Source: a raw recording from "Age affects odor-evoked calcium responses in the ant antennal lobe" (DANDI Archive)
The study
The authors image odour responses in the antennal lobe of living clonal raider ants and ask whether odour coding differs between nurse-like (about two weeks old) and forager-like (about two months old) workers. Five general odorants, two alarm pheromones or paraffin oil solvent were given.

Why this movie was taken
It is one of many recordings in that comparison, not chosen for what it shows. A 60-day-old worker received 48% isopropanol, a general odorant, triggered from 2.4 to 7.4 s. GCaMP6s, in Orco-positive olfactory sensory neurons, reports calcium in their axons in the glomeruli. Right antennal lobe, two-photon; up is lateral, right anterior, though the picture may be rotated or mirrored. Top row: mean of 4 planes 25-70 µm deep; bottom: 4 planes 85-130 µm. Left: fluorescence; right: change from the first 3 volumes (dark grey none, brighter a rise, black a fall). 40 volumes, 1.21 s apart, 0-47.18 s; 0.385 µm per pixel. Only 8 of 33 planes are used, so some glomeruli are missed. Planes were aligned in x and y only: depth motion can cause flicker or mottling, and bleaching slow dimming.

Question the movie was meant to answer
Does calcium in the antennal lobe of this older ant change around the isopropanol stimulus, and if so where, when and in which direction?

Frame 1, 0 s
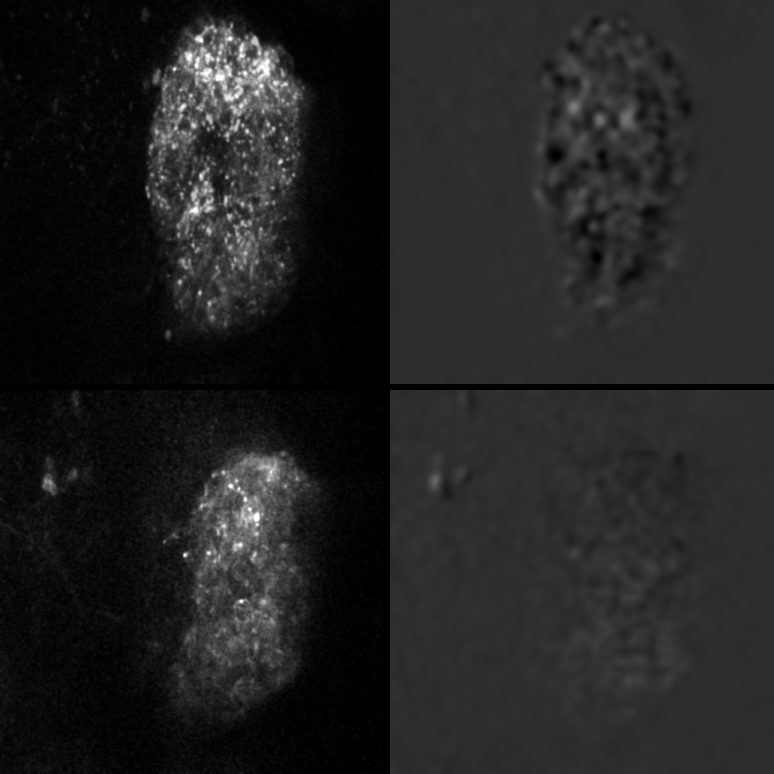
The antennal lobe is at rest, waiting for odour. Each olfactory sensory neuron in the antenna sends an axon into this lobe, and in insects generally, axons of neurons expressing the same receptor converge on one glomerulus, where they synapse onto projection neurons and local interneurons. Clonal raider ants have roughly 500 glomeruli. When an odorant opens receptor-Orco channels, spikes travel down the axon and calcium enters its terminals, so GCaMP6s brightens there; the movie reads the input to the lobe, not its output. Isopropanol, due at 2.4 s, tests which terminals in this forager-aged worker are recruited.

For now, the axons show their resting GCaMP6s fluorescence. They fill an oval neuropil with dense bright puncta, probably terminal swellings, most concentrated toward the lateral end of the shallow planes; the darker pocket near the centre probably holds few labelled axons. The deeper neuropil is dimmer and smoother, with a few bright puncta, though scattering also weakens signal there. Resting brightness mixes reporter amount, axon density and calcium, so it does not rank activity. The change map shows only fine, mixed rises and falls in the shallow lobe, without a glomerulus-sized patch. Since this volume belongs to the baseline itself, that mottling most likely reflects slight tissue motion rather than odour-driven calcium.

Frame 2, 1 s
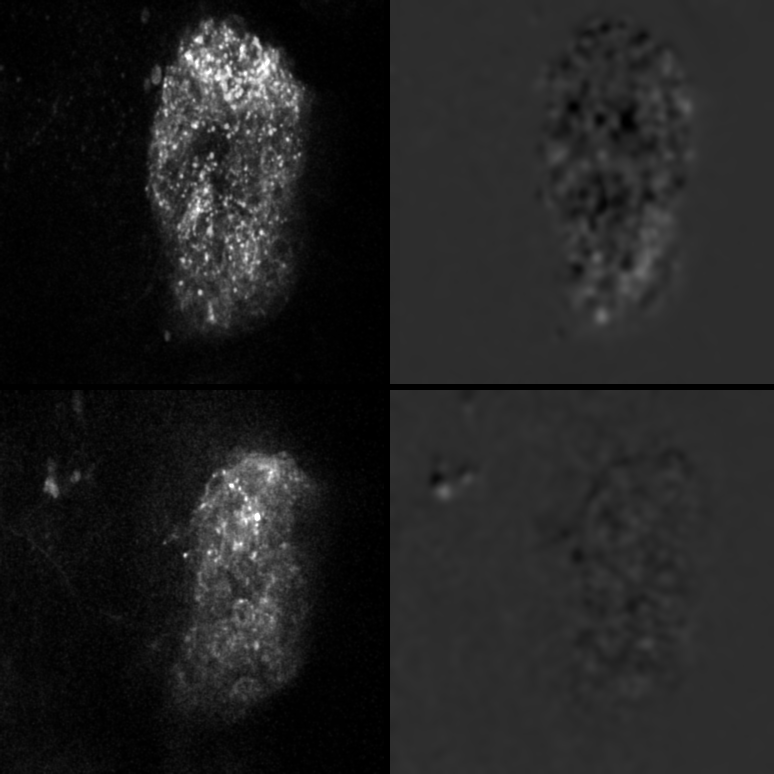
The lobe is still waiting for odour, because this volume falls about a second before the isopropanol trigger, so nothing here can be an odour response. What changed is probably the tissue's position. In the shallow lobe, fluorescence is now slightly above baseline along the anterior side of the medial half and at the medial tip, and below it through the centre and lateral part. Several spots near the lateral end that were up at 0 s are now down.

Sensory axons can fire spontaneously, but that would be expected to brighten terminals within particular glomeruli. Here the puncta themselves look rearranged, as if the planes cut a slightly different depth, and a labelled body outside the deep lobe shows a rise beside a fall, as a small displacement would give. The deeper neuropil barely changes. This sets the bar: a calcium response must exceed this mottling, fill a glomerulus-sized region and persist across volumes.

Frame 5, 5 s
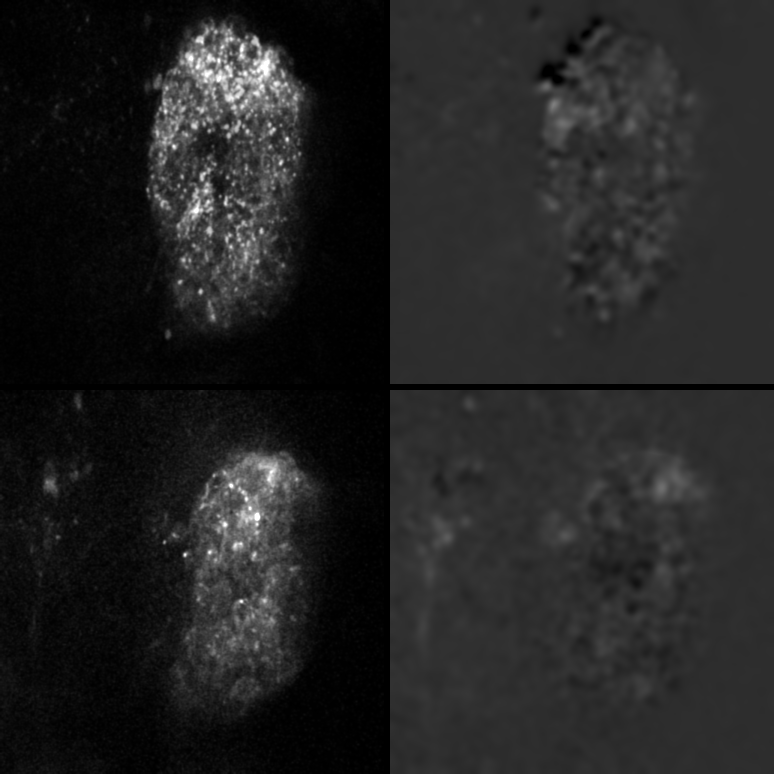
Isopropanol was triggered about 2.4 s ago, and two groups of axon terminals may be starting to respond. In the deep lobe's lateral-anterior corner, GCaMP6s rises by about a quarter across a patch wide enough for one or a few glomeruli; at 4 s that corner had not yet risen above the rest of the lobe. If this is calcium, axons whose receptors bind isopropanol are firing into that corner while most others stay near baseline. Onset a second or two after the trigger would fit odour delivery plus the reporter's slow rise.

A patch of similar strength and size appears just inside the shallow lobe's posterior-lateral edge. There, however, the tissue has also moved: fluorescence falls sharply along the edge itself, and labelled structures outside the deep lobe look different. That pairing resembles displacement more than inhibition of sensory axons, so the shallow rise could be partly motion, and both patches remain provisional until they persist. A thin arc that brightened along the deep lateral margin at 4 s is probably motion too. The medial shallow lobe's rise at 1 s became a fall at 2 s, just as the trigger opened and too early for odour to act, supporting motion as its cause.

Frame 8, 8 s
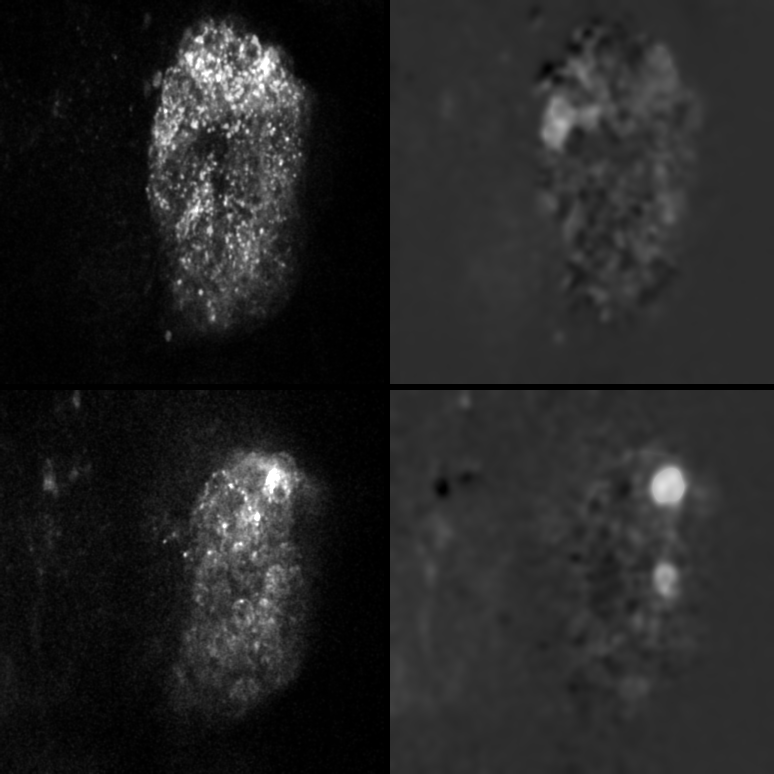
Isopropanol has now clearly recruited a small set of sensory axons. The provisional patch in the deep lobe's lateral-anterior corner has condensed into a compact, rounded, glomerulus-like unit: GCaMP6s jumped there by 6 s and has now at least doubled, so the terminals are visibly brighter in the fluorescence itself. A second unit, more medial along the anterior margin, emerged at 6 s and is up by about 60%. Its rim brightens slightly more than its middle, perhaps because sensory terminals concentrate in the glomerular rim. A third, fainter patch is appearing just medial to it. Most deep neighbours stay near baseline, as expected if few receptor types detect this alcohol well.

The shallow posterior-lateral rise has grown steadily over four volumes and now matches the second unit, so calcium looks likely there, although motion still contaminates that edge. The shallow lobe as a whole is also several percent above baseline, a little more near its lateral-anterior end; weakly driven axons, scattered light from below or slight displacement could each explain this. The persistent falls at the shallow edge and outside the deep lobe do not indicate inhibition.

The trigger ended about a second ago, yet the signals have not declined; lingering odour, continued firing or GCaMP6s's slow decay could explain this.

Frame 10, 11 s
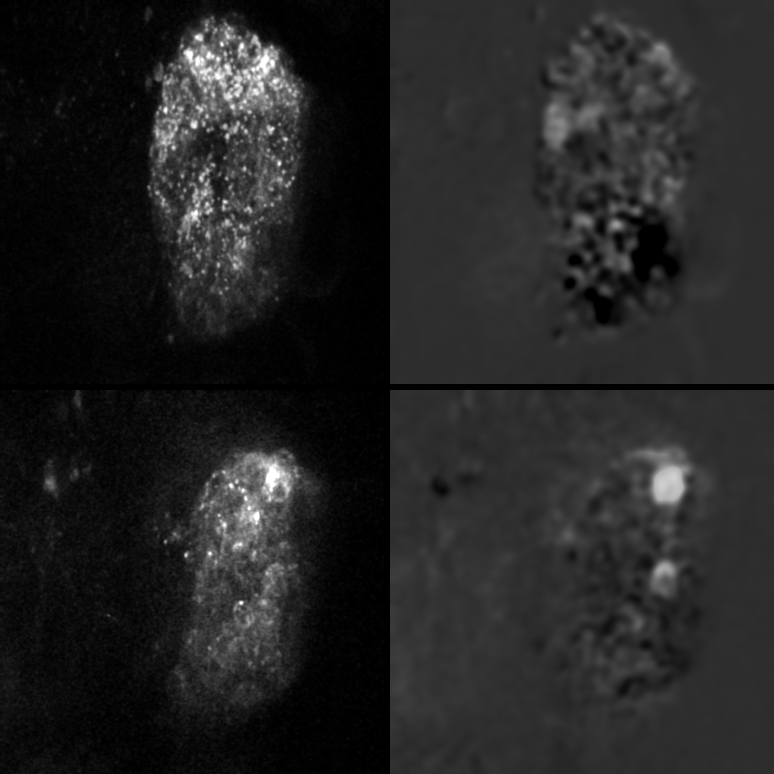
Isopropanol-recruited axon terminals still hold strongly raised calcium about 3.5 s after the trigger ended. The deep lateral-anterior glomerulus has just begun to ease, to about twice its resting fluorescence, while the more medial anterior unit stays close to its peak and again looks brighter around its rim than in its middle. Lingering odour at the antenna or continued firing probably contributes, since GCaMP6s decay alone should have lowered the signal more by now. The faint third patch just medial to the second unit reached its strongest level at 10 s, about a quarter above rest, so a third deep glomerulus was probably weakly recruited.

The shallow posterior-lateral patch persists at reduced strength even though the fall on the adjacent edge has largely gone. That separates it from the displacement seen at 5 s and strengthens the case for calcium.

The medial shallow lobe drops abruptly within one volume, but this is probably not inhibition: its puncta are rearranged, its anterior margin has drawn inward, and rises sit among the falls. The brain likely moved, perhaps through muscle contraction. The thin rise along the deep lobe's lateral margin strengthens in the same volume, so it is probably motion as well.

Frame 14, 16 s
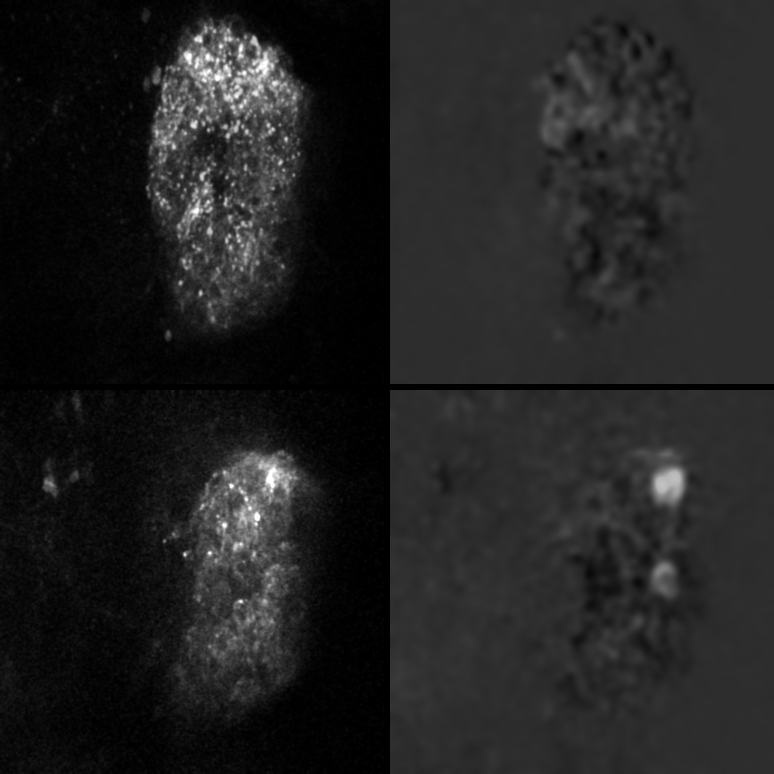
The recruited axon terminals are losing calcium slowly, about 8 s after the trigger ended. GCaMP6s in the deep lateral-anterior glomerulus has fallen gradually since about 11 s, from at least double its resting level to roughly 75% above it. The medial anterior unit has slipped from about 60% to about 40% above rest and keeps its rim-weighted rise. So slow a decline makes continued firing likely, perhaps from lingering isopropanol or slow receptor shut-off; input recordings alone cannot separate these.

The shallow posterior-lateral patch has faded faster, from about 60% at its height to less than 20%, becoming a faint, uneven rise that extends inward. Its gradual decline suits a briefer calcium response, though movement still blurs its borders.

The medial shallow fall lasted through 13 s, then vanished within one volume at 15 s as the puncta and medial margin returned towards their earlier arrangement. That supports brain movement over inhibition. Falls in the deep lobe's middle became clearer with this return, so they are probably displacement too. The thin deep lateral-margin rise weakened at the same moment, which ties it to the movement as well.

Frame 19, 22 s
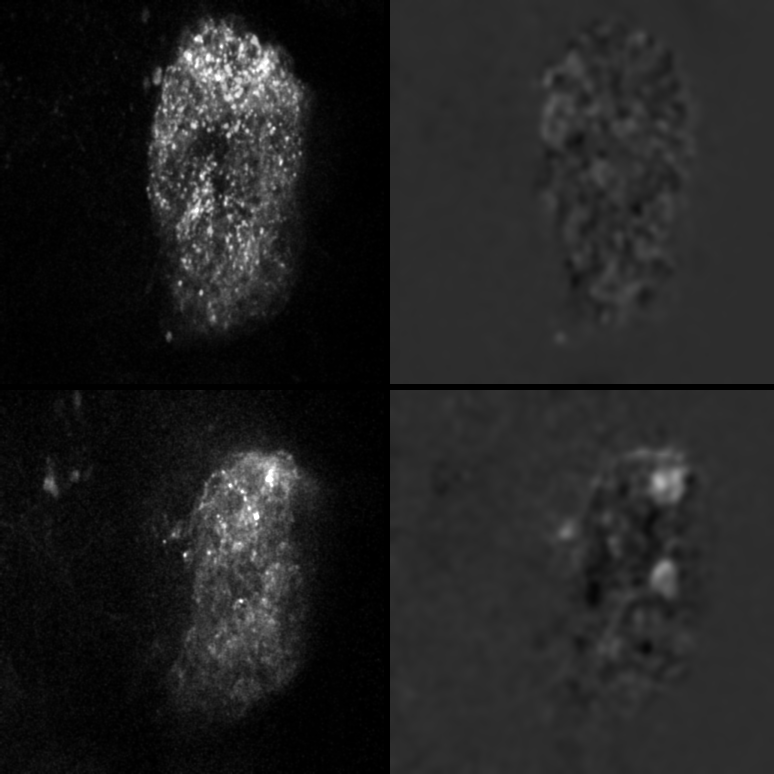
The two strongest isopropanol-recruited deep glomeruli are recovering at different rates. Calcium in the lateral-anterior terminals keeps falling, leaving a dimmer, uneven patch about 50% above rest, while the medial anterior unit has not declined since 16 s and stands about 45% above rest, so the gap between them has almost closed. More than 14 s after the trigger ended, both remain well above baseline. A shared lingering odour supply alone would not readily explain the difference. The two receptor types may differ in sensitivity or shut-off, or the terminals in calcium clearance, although depth drift could also contribute.

The medial unit now looks more evenly filled, which weakens the rim-terminal explanation; a slightly different depth could expose its middle.

The shallow posterior-lateral response has nearly sunk into the mottling. The deep lateral-margin rise persists at a steady, low level. Together with a small spot growing just posterior to the deep lobe and scattered falls inside it, it probably reflects slow tissue drift rather than new excitation or inhibition.

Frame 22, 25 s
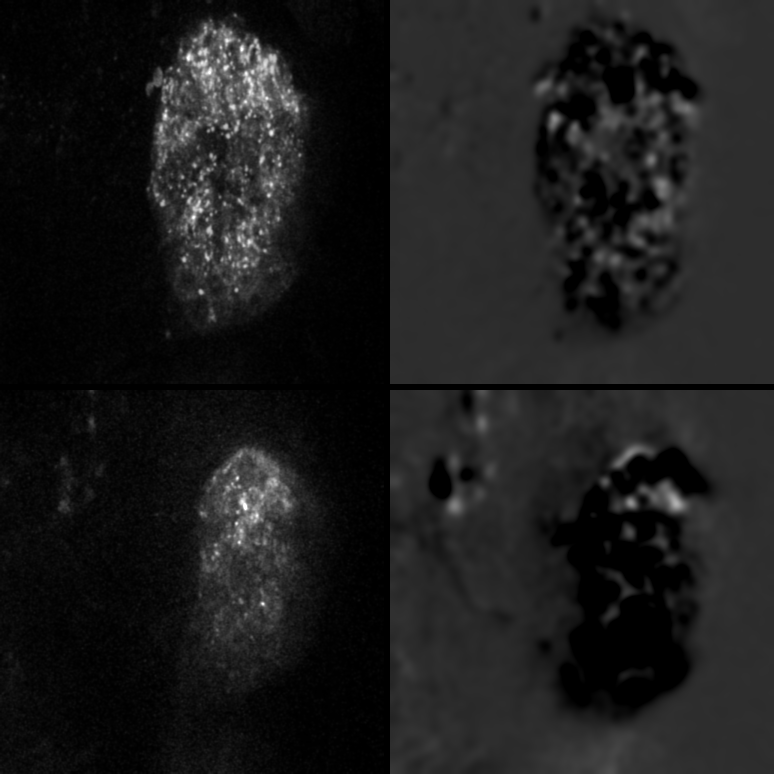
The brain has moved abruptly in the ant's head, so the fading isopropanol response can no longer be followed reliably. Until 24 s, terminals in both deep glomeruli kept their raised calcium, at roughly 50% above rest in the lateral-anterior one and 40% in the medial anterior one, with little change over the last two volumes. Then, within one volume, fluorescence fell across most of the deep lobe.

Inhibition of sensory axons is an unlikely cause. The deep neuropil shows a narrower, dimmer outline with rearranged puncta, labelled bodies outside it show paired rises and falls, and the shallow lobe is mottled too. The planes probably now cut another depth, perhaps nearer the lobe's far side, after a muscle contraction. A rise beside the lateral-anterior corner may be the displaced responsive glomerulus; the medial unit cannot be identified, so its loss is not recovery.

At 23-24 s, the shallow posterior-lateral edge fell again without the earlier strong rise inside it, which favours a real calcium contribution to that rise.

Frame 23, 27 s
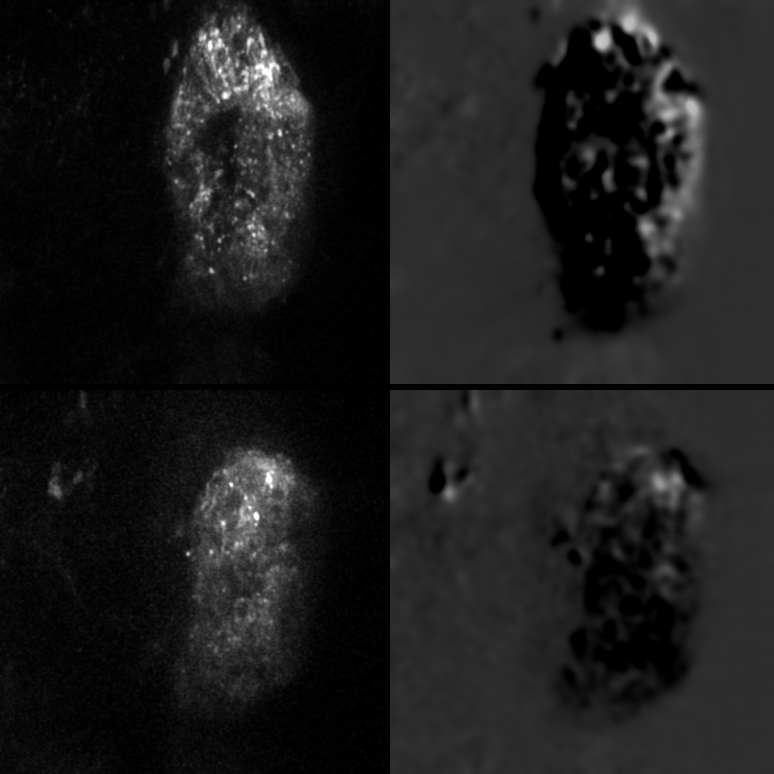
The brain is still displaced in the shallow planes while the deep planes are already returning. The shallow lobe sits more anteriorly, its medial end is drawn laterally and its puncta are rearranged. Fluorescence falls from its posterior margin through its middle and rises along almost the whole anterior margin. Such an opposed pair spanning many glomeruli fits tissue displacement, not simultaneous inhibition and excitation of sensory axons; the larger dark pocket also suggests another depth.

The deep lobe has meanwhile widened and brightened again, and its broad fall has partly reversed within one volume. This supports the reading that the fall was motion. If each volume is scanned from the surface downward, a single movement of about a second would catch the deep planes of the last volume and then the shallow planes of this one; tilting or stretching of the brain is the alternative.

A rise remains near the deep lateral-anterior corner, where residual calcium in the isopropanol-recruited terminals is plausible. However, it adjoins a fall and contains displaced bright puncta, so its strength cannot be read as response decay. The medial anterior unit shows through as a faint rounded patch among falls.

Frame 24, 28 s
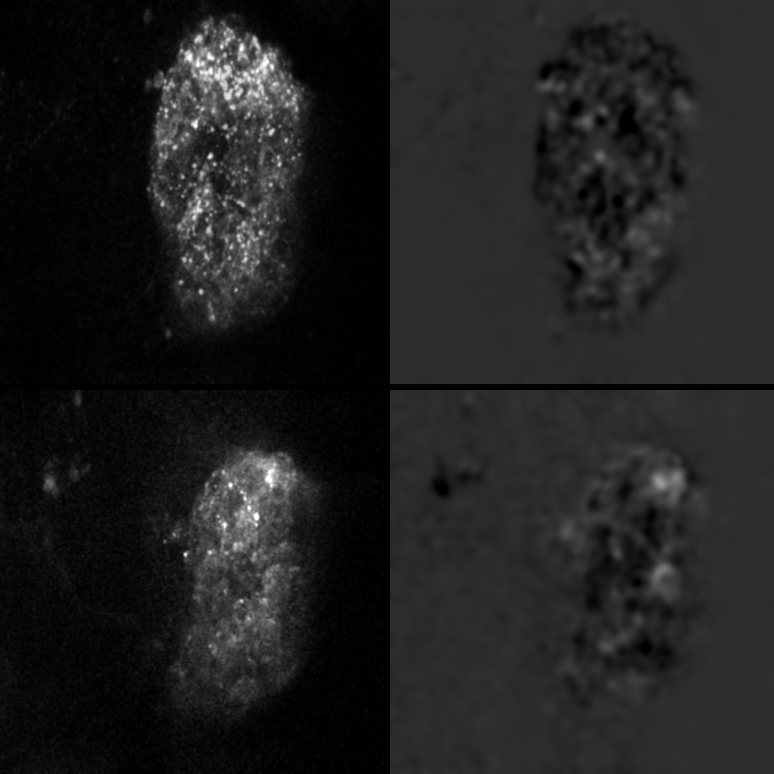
The brain has settled back close to its earlier position, and both isopropanol-recruited glomeruli reappear with calcium still raised about 20 s after the trigger ended. The shallow lobe regains its earlier outline and dense puncta, and its broad fall and opposed anterior rise collapse into weak mottling within one volume. That reversal confirms displacement rather than widespread inhibition and excitation of sensory axons.

In the deep lobe, the lateral-anterior terminals again form a compact rise, and the medial anterior unit returns as a rounded patch, so its disappearance was indeed motion, not recovery. Its rim is brighter than its middle again, which revives the rim-terminal explanation I weakened at 22 s, though depth still matters. Such persistence probably reflects continued firing or slow calcium clearance.

The shallow posterior-lateral edge keeps only a small rise beside a fall, so no response is separable there. Remaining falls in the deep lobe and a labelled body outside it suggest realignment is incomplete.

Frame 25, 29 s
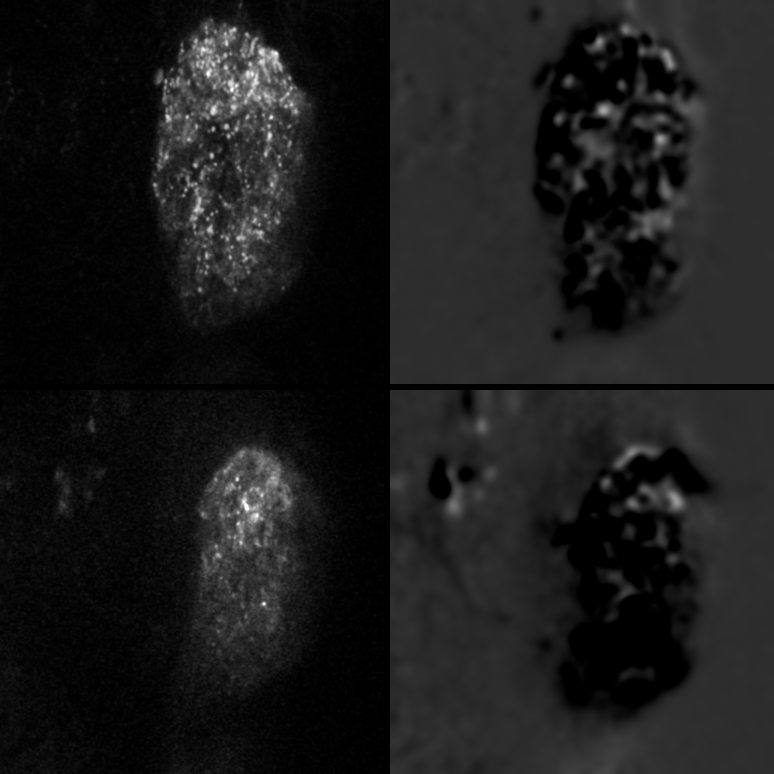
The ant's brain has moved again, so its settling at 28 s was only a pause between movements and the isopropanol response is once more unreadable. Within one volume, fluorescence falls across most of the deep lobe, most completely in its medial half, where the neuropil turns dim and smooth and its outline narrows, much as at 25 s. Sensory axons losing calcium would not also shift the labelled bodies outside the lobe, yet these have moved medially and anteriorly, leaving falls beside new rises. The shallow lobe's puncta are rearranged too. Repeated muscle contraction probably tilts the lobe and brings other depths into the planes.

A rise just medial to the lateral-anterior corner, bordered by a strong fall at the corner itself, may be the displaced responsive glomerulus, still holding calcium. A small ring of bright puncta nearby could be terminals around another glomerulus's rim brought into view, rather than newly excited. The medial anterior unit is lost again, which says nothing about its recovery.

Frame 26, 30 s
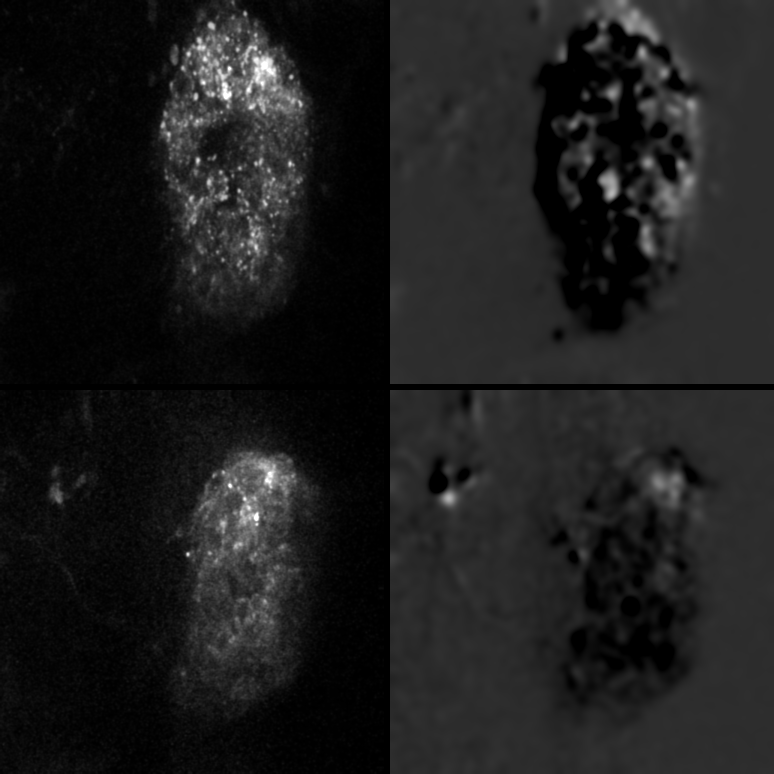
The brain is still moving, but the deep lobe has swung back towards its earlier position, and the isopropanol-recruited lateral-anterior axon terminals show through again. Their rise is compact and sits just inside the corner, with only a small fall beside it. Calcium there probably remains raised about 23 s after the trigger ended, although its level cannot yet be compared with 28 s. The fall over the rest of the deep neuropil has weakened greatly within one volume as its outline widened, confirming that most of the loss at 29 s was displacement rather than inhibition. The small ring of puncta has gone, which fits a passing change of depth. A very faint patch lies where the medial anterior unit was, too weak to read.

The shallow lobe has instead shifted anteriorly and laterally. Falls line its posterior margin and medial end, while rises line its anterior margin and lateral tip, much as at 27 s. The isolated bright patch near its centre lies among rearranged puncta, so it is probably not a new response. Shallow and deep tissue again disagree, consistent with a brief movement caught partway through the volume scan, or with tilting or stretching.

